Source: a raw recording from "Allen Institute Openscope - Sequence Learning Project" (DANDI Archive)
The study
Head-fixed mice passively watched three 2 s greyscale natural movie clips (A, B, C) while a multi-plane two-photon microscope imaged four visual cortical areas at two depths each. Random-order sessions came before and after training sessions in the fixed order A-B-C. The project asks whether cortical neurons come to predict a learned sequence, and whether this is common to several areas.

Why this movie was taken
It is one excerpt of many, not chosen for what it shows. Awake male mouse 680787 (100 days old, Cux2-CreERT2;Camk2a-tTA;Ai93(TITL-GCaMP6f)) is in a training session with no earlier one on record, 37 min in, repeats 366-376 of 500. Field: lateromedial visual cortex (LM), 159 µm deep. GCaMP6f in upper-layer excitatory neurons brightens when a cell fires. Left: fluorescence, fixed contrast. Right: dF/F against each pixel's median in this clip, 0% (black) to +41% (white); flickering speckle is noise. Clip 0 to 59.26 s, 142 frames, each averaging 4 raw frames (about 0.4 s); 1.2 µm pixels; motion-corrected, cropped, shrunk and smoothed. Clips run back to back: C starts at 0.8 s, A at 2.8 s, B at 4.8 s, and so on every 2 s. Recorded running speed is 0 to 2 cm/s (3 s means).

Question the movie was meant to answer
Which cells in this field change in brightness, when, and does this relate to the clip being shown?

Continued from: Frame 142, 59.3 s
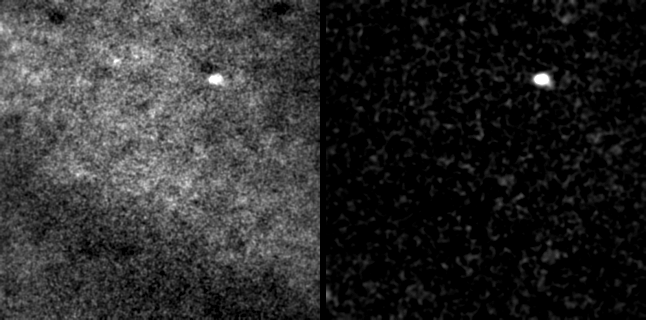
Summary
Layer 2/3 excitatory neurons in LM fired sparsely: usually zero to a few somata were bright at once, and most signals faded within about a second. Part of this activity formed a repeating sequence locked to the movie. An upper cell, often with an upper-left corner cell, fired within about 0.3 s of every C-to-A switch, sometimes weakly. A central cell followed within about 0.5 s of A's onset in all ten passes. Below-centre cells then fired 0.7-1.2 s into A, the main one clearly in six passes; a mid-right-edge cell fired 0.8-1.2 s into eight As, and a lower-left cell late in five. A different, low right-edge cell fired early in C, clearly in six of ten passes and weakly in one, and never in A or B. B drew weaker cells. The nine-cell burst at 0.8 s recurred only in part, at 18.9 s. The movie ended with one upper right-hand neuron bright into B.

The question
Largely answered. Individual cells brighten at particular moments of particular clips: about half of the 46 sites that brightened strongly were locked to the 6 s cycle (p ≤ 0.01 against shuffled passes), though one large event inflates a few of these. In a random-order session of the same field three days later, the central cell fired in nine of nine complete As, whatever came before, and in no B, C or grey period; the below-centre cell did the same. These two are therefore driven by A's images and need no prediction. The low right-edge site was active only in C. The upper cell fired after all six Cs whichever stimulus followed, and at most faintly at other switches. It is therefore tied to C's end rather than A's images, but that session followed training, so a learned expectation of A after C is not excluded. Missing passes do not prove silence: in this mouse line most one- or two-spike events go undetected under typical imaging [PMC8060029].

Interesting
1. Different cells mark successive moments of a 2 s clip, from the upper cell at the switch to the lower-left cell near A's end. Most neurons in other mouse visual areas likewise prefer particular segments of a movie [PMC10619982]. I am confident in the order and in the cell identities, whose positions repeat to within about 2 µm. A's frames shuffled or shown alone would separate image tuning from local circuit dynamics.

2. The upper cell is the best candidate for anticipation, because it fires at the end of C without needing A. It may simply prefer C's last images. My confidence in a learned origin is low. Its response after C in the random-order session before training would decide this.

3. Responses vary greatly between passes: the low right-edge cell skipped three Cs, and the below-centre cell ranged from absent to saturated. Arousal, eye position or adaptation could set this gain even in a nearly stationary mouse. I am sure of the variability, not of its cause. Comparing single-trial responses with pupil size and gaze would help.

